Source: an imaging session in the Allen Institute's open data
# When a grating ends, two visual areas often pause together

In this quietly sitting mouse, the removal of a grating changed the mean activity of visual cortex far more than its presence did. A grating filling the screen left the average cell about as active as a grey screen. But a fifth of a second after the grating vanished, activity often collapsed through the imaged depth of two cortical areas, and then returned. In one deep field of each area the collapse was close to all-or-none. These two fields usually paused together or not at all, and when they paused, the cells of the higher area that normally signal the end of a stimulus lost most of their response.

The experiment was designed to find responses to broken expectations, and it found little sign of them. The response to an identical stimulus depended much more on whether the network paused, how aroused the animal was and where its eye had drifted.

## The cells and the experiment

Primary visual cortex (V1) receives the main visual input from the thalamus. The lateromedial area (LM) is one of its chief targets and projects back to it. Both were imaged together, at 60, 200, 325 and 423 µm below the surface, 9.5 times a second for 74 minutes. The mouse, a four-month-old male, expressed the calcium indicator jGCaMP8s in the cell bodies of both excitatory and inhibitory neurons, which cannot be told apart here. There were 1,245 cells in V1 and 935 in LM after likely duplicates were removed. Activity is given as percentage change in fluorescence (ΔF/F). Zero means a cell's baseline, which need not be silence.

The mouse had no task and moved its wheel only 4% of the time. For 28 minutes it watched 1,248 rounds of a sequence: drifting gratings at 90°, 45°, 0° and 45°, then a grey blank, each lasting 0.27 s. Occasionally the third item was replaced by a 90° grating, a 45° grating, a blank or a whole-screen flash, 35 times each. Before and after the sequence came isolated gratings in 14 directions, each shown for 0.37 s and followed by 0.33 s of grey. Later blocks included a stream of gratings in random order with occasional blanks, one grating repeated with variable gaps, and a noise film.

The cells were strongly visual. Tuned responses began about 0.1 s after a grating appeared, 74% of cells distinguished grating directions, and 88% responded repeatably to the film.

## The end of a grating pulls most cells down

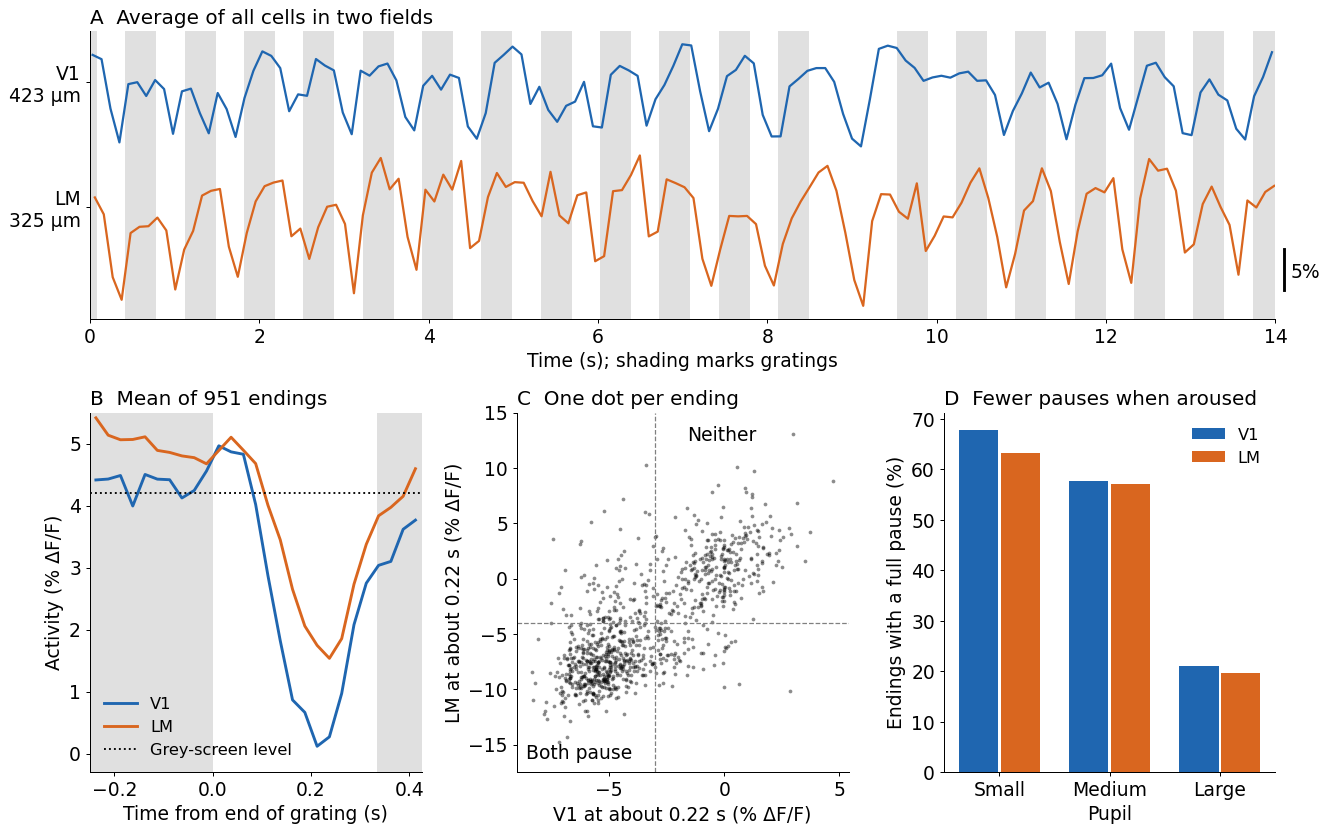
Across 951 endings of isolated gratings, mean activity fell from 4.7% to 0.8%, reaching its minimum 0.21 to 0.24 s after the screen turned grey (panels A and B). The trough was about 0.18 s wide at half its depth. Activity fell significantly in 89% of V1 cells and 66% of LM cells, and the trough appeared at every depth.

This was more than a response fading. When a grating was left out and the screen stayed grey, the same cells averaged 4.2%, so activity dropped far below its grey-screen level and climbed back with no stimulus to drive it. The trigger was the loss of the pattern. The trough followed stationary as well as drifting gratings, and kept the same delay after a single grating or a one-second sequence. It did not occur when one grating replaced another, or at the moment when an omitted grating would have ended.

The trough was equally deep when the wheel was still, and it did not behave like stray screen light. The flash did leak into the microscope, but that signal was immediate and equal in cell bodies and the tissue around them. The trough was delayed and twice as large in cell bodies.

The likely explanation is a brief network-wide interruption of firing, resembling the down states of sleep. Other work shows that awake mouse cortex can do this. Electrical stimulation of deep layers produces an off period of about 120 ms and a rebound, with a similar pattern in the thalamus (Claar and colleagues, 2023). Visual stimuli can also set off 3–5 Hz swings of membrane potential in V1 (Einstein and colleagues, 2017), a rhythm tied to the thalamocortical loop (Nestvogel and McCormick, 2022). My guess is that a grating sustains both excitation and inhibition, and that when it ends excitation falls first and recurrent activity briefly fails, though the dip could also begin in the retina or thalamus. These images are too slow to distinguish a lone pause from the first cycle of such a rhythm.

## In two deep fields the pause either happens or fails, usually in both

The average conceals two outcomes. In V1 at 423 µm and LM at 325 µm, single endings fell into two clusters, one far below the usual level of activity and one near it (panel C, where zero is the usual level). I call the low cluster a full pause, and from here on an area's pause means a full pause in its field. It followed 60% of isolated gratings in V1 and 58% in LM.

When V1 paused, LM paused 82% of the time. When V1 did not, LM paused only 21% of the time. The areas agreed on 81% of endings, against 61% expected from their shared dependence on grating direction, pupil size and block. They did so even though the two imaged patches viewed parts of the screen roughly 25° apart.

Arousal shifted the odds (panel D). V1 paused after 68% of gratings when the pupil was small and 21% when it was large, and LM went from 63% to 20%. Large pupils made up only 7% of endings, nearly all during or soon after two bouts of running. But more than 30 s from any running, a moderately wide pupil still lowered V1's rate, from 68% to 52% after isolated gratings and from 38% to 17% in the sequence. Only one of the session's first 20 gratings ended in a full pause, compared with 12 of the third set of 20, a larger change than the narrowing pupil would predict. The stimulus mattered too. The rate ranged from 45% to 76% across directions, and was only about 30% for blanks in the sequence, the random stream and the block with variable gaps.

The all-or-none description has limits. At least a quarter of apparent failures in V1 had a dip slightly earlier or later. The three upper fields of V1 did not split into two clusters. They dipped after 86% of the isolated gratings that brought no full pause, by 2.7 percentage points on average against 3.7 with one. Averaged over all depths, a large pupil therefore reduced the drop in V1 only from 3.6 to 3.0 points, whereas in LM it went from 2.9 to 1.1.

Two outcomes from one stimulus suggest a deep network near a tipping point. The connections between V1 and LM, or their shared loops through the thalamus, could carry both over it together, while the neuromodulators of arousal hold them back. Recovery was quick: the tuned response to the next grating, a third of a second later, was only about 5% smaller after a pause.

## LM's offset cells lose their response when the network pauses

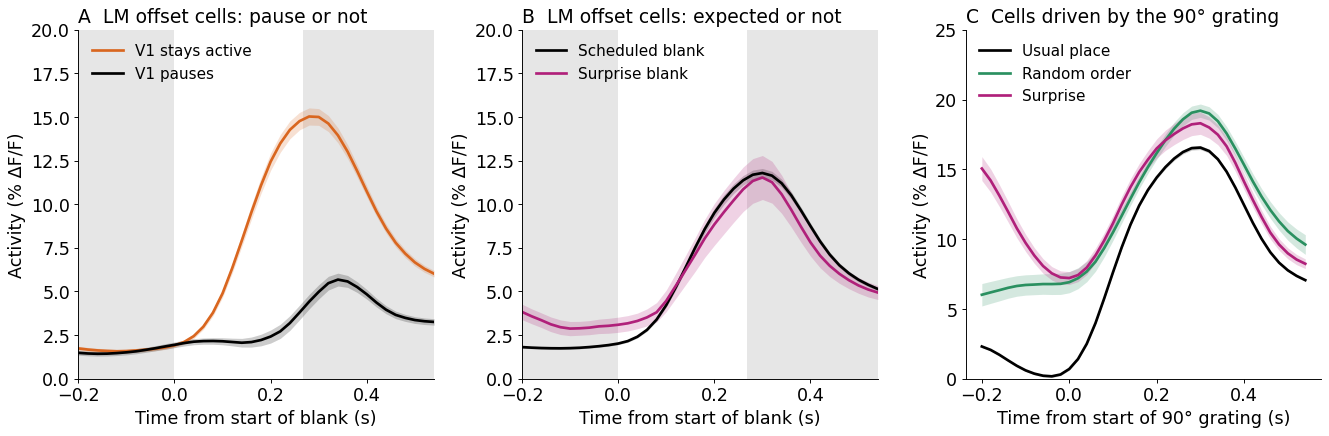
Against the general fall, 106 cells became more active when a grating ended. These offset cells made up 8.4% of LM and only 2.2% of V1. More than 90% also rose at endings in each of three other blocks. Most of them (84%) were less active during gratings than on grey, so they are probably inhibited by the pattern and released when it goes.

One might expect these cells to cause the pause, as inhibitory neurons firing while the rest are quiet. The evidence points the other way. In the sequence block, which played no part in selecting them, the 79 offset cells of LM rose by 11.4 points when deep V1 stayed active and by just 1.6 points when it paused (panel A). Pause trials left only a small, late bump. The pupil was small and the wheel still in both sets of trials. Other LM cells differed between those trials by only 1.7 points, and subtracting the surrounding tissue's signal in full did not remove the effect.

The same physical event therefore gives LM either a burst in a specific group of cells or a general lull. The pause may cut off the excitation that these cells need. Alternatively, a strong early offset response may keep the network going and prevent the pause. This recording cannot order the two.

V1's few offset cells were delayed instead. They stayed low during a pause and then rebounded, so that 0.4 s into a longer grey gap they had risen by 6.9 points after a pause and 3.7 without one. At least three cells 423 µm deep in LM also escaped the rule, rising about as much or more during the pause itself. None was active when V1 paused without the screen going blank, so none is convincing as a cell that generates pauses.

## Surprises are treated much like ordinary stimuli

The sequence contained a direct test of expectation. A blank after the second 45° grating was scheduled, whereas a blank after the first was a rare surprise. Both followed the same grating, and V1 paused after 31% of each (11 of the 35 surprises). The offset cells of LM rose by 8.3 ± 0.2 points for the scheduled blank and 6.8 ± 1.2 for the surprise (mean ± standard error), and reached almost the same peak (panel B). Nor did the cortex fill in the missing item. Cells driven by the 0° grating reached 13.3% when it appeared and 1.1% when it was omitted.

A surprise 90° grating excited 15% of all cells more than the usual 0° grating did. Ordinary tuning accounts for most of this: the pattern of differences across cells correlated at 0.86 with the difference between those two gratings in the random stream. The 172 cells driven by 90° reached 16.5% for the surprise and 16.7% in random order, a ratio of 0.98 (95% interval 0.89 to 1.08; panel C). They reached somewhat less, 14.5%, for the same grating in its usual place. That could be a small effect of expectation, but there the grating follows the blank and the cells start from a much lower level. The surprise 45° grating, which merely repeated the item before it, was not enhanced over random order either, and no surprise reliably dilated the pupil.

Responses to the three standard gratings were as large in the last eighth of the block as in the first. The one hint of lasting adaptation was weak. From before to after the sequence, responses to its three directions grew by 7%, while responses to the other eleven grew by 17%, a gap within the scatter among directions.

Other experiments have found enhanced responses to unexpected gratings in the upper layers of V1, using sequences that rotate predictably (Tang and colleagues, 2023). A small effect of that kind remains possible here. The 33 cells driven by 90° in upper V1 were 15% more active for the surprise than in random order, although they were also 8% more active for the expected 90° grating. Half an hour of this particular sequence, in a passive mouse, produced no general enhancement. Tuning and recent stimulus history are sufficient to explain most of what the surprises did.

## On a grey screen, the middle depths of V1 keep climbing

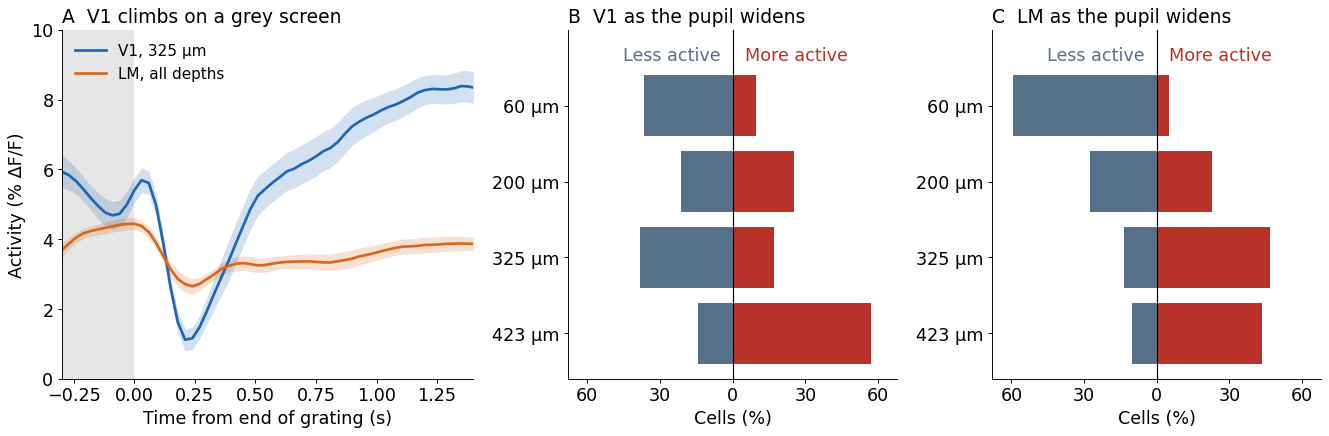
The block with variable gaps left the screen grey for at least 1.4 s on 61 occasions. After recovering from the trough, the middle depths of V1 kept climbing (panel A). Cells at 325 µm averaged 5.2% during the grating and 8.2% after more than a second of grey. At this depth 34% of cells were significantly more active on grey and 13% were less active. Cells at 200 µm also overshot, from 3.4% to 5.0%. V1 at 423 µm only returned to its driven level of 2.5%, LM went from 4.3% to 3.8%, and the pupil did not change.

The size of the overshoot owes much to the one grating used, 0°, which was one of the two weakest directions for the cells at 325 µm. Among the isolated gratings, nearly a second of grey brought them to 6.3%, against 5.6% for the average direction.

At these depths a full-screen grating thus seems to concentrate activity in a tuned minority while holding down many other cells. Large stimuli are known to recruit strong surround inhibition, and the slow climb may reflect release from it. Anticipation of the next grating cannot be excluded.

Activity on grey retained some of the structure of evoked activity. In LM, cells with similar direction tuning fluctuated together about twice as strongly as cells with unrelated tuning (mean correlations of 0.055 and 0.025). In V1 the contrast was weaker, 0.063 against 0.045, as if a more general fluctuation dominated there. Preferential connections among similarly tuned cells would produce such a pattern, as would after-effects of the preceding grating.

V1 also paused without the screen going blank, 412 times in the final 22 minutes of moving gratings, film and small patches. Two-thirds of these pauses came during a continuously drifting grating, loosely timed to its bars. The upper-layer cells dropped in a pattern resembling that after endings (correlation 0.53), but LM joined only 23% of these pauses. The disappearance of a large pattern seems especially good at making the two areas pause together.

## Mild arousal favours the deep cells

Even while the mouse was not running, its pupil widened and narrowed, and cells at different depths followed in opposite directions (panels B and C). During the sequence, 59% of the most superficial LM cells became less active as the pupil widened and 5% became more active. In superficial V1 the figures were 37% and 10%. At 423 µm the balance was reversed: 57% of V1 cells and 43% of LM cells became more active, while 14% and 10% became less so. The reversal remained after leaving out fidgets and allowing for eye position.

At 325 µm the areas disagreed. V1 cells there leaned towards suppression and LM cells towards activation. The V1 cell bodies were small, about 13 µm across, and those in LM about 17 µm. The two fields that activated most strongly with the pupil, V1 at 423 µm and LM at 325 µm, both held large cells and were also the two with the clearest full pauses. I suspect that both lie in layer 5, although no histology confirms it.

The deepest cells followed the pupil more positively than the most superficial cells in every other block. Outright superficial suppression was less general, being clear in V1 only during the sequence and in LM in just two of the seven other blocks. Actual running raised mean activity at all depths. Voltage imaging has shown that arousal hyperpolarizes LM (Shimaoka and colleagues, 2018). The present session suggests that such an effect could belong to the upper layers, while the deep layers gain steady excitation and pause less often. The deep rise was a smooth shift shared with the surrounding tissue, however, so blood flow or slight brain movement could contribute to it.

## A drifting eye changes which cells respond

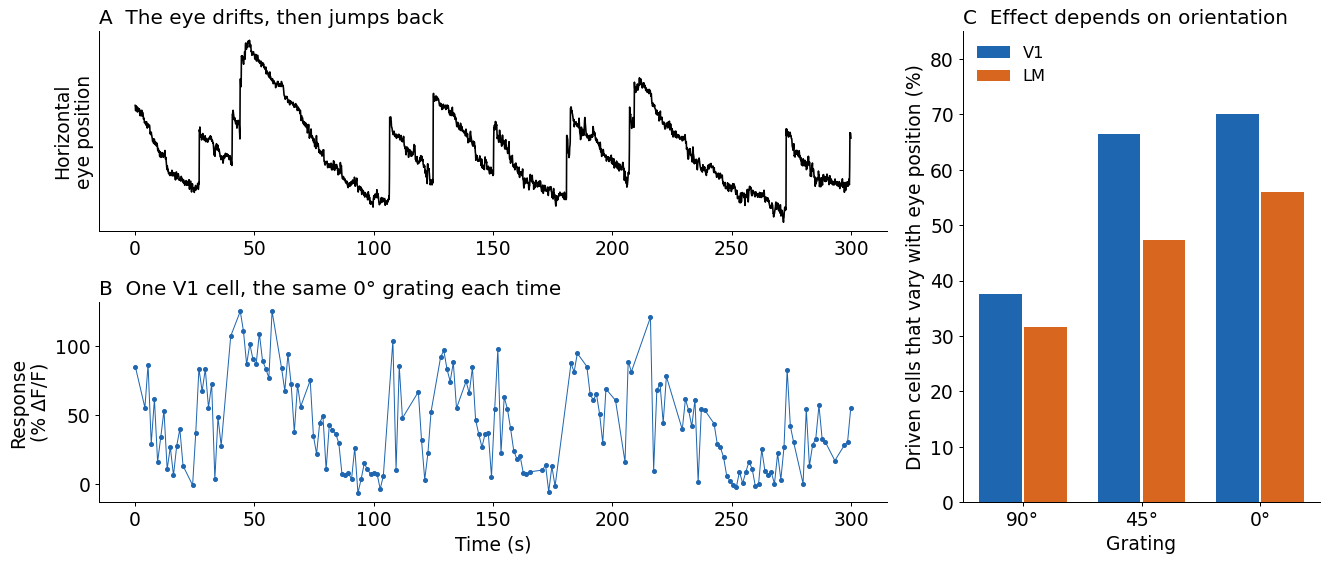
The eye slid slowly sideways and then jumped back, 65 times during the sequence, at a median interval of 25 s (panel A). Many cells followed this sawtooth. In one of the most extreme V1 cells, the response to the same 0° grating went from 15% to 69% between the two outer thirds of the eye's range (panel B). Another cell changed the opposite way, from 13% to 4%.

The jumps came with small pupil dilations, and 84% with a twitch of the wheel, so arousal and movement are rival explanations. But after allowing for pupil size and elapsed time, eye position still affected 70% of the V1 cells driven by the 0° grating, compared with 38% of those driven by 90°. In LM the figures were 56% and 32% (panel C). The contrast narrowed but persisted after also allowing for the time since each jump.

Geometry probably explains this. Each grating began with its bars in the same position and drifted only about half a cycle. A cell that needs a bright or dark bar in a particular place could get it at one eye position and miss it at another. A sideways shift changes the retinal image of vertical bars and hardly changes that of horizontal ones, which fits if 0° was vertical, as I assume. LM's weaker dependence fits its larger receptive fields. The remaining effect at 90° shows that geometry is unlikely to be the whole explanation. A sequence that repeated exactly on the screen did not repeat exactly in this cortex.

## What this session suggests

These measurements come from one mouse on one day, and the mechanisms are inferences. They suggest that in quiet wakefulness, V1 and LM behave as a coupled network that the loss of a stimulus can briefly shut down, taking most of LM's signal of that loss with it. If this holds in other animals, a response to a missing stimulus will depend heavily on whether the network paused on that trial. Electrical recordings from deep cortex and thalamus together could show where the pause begins.

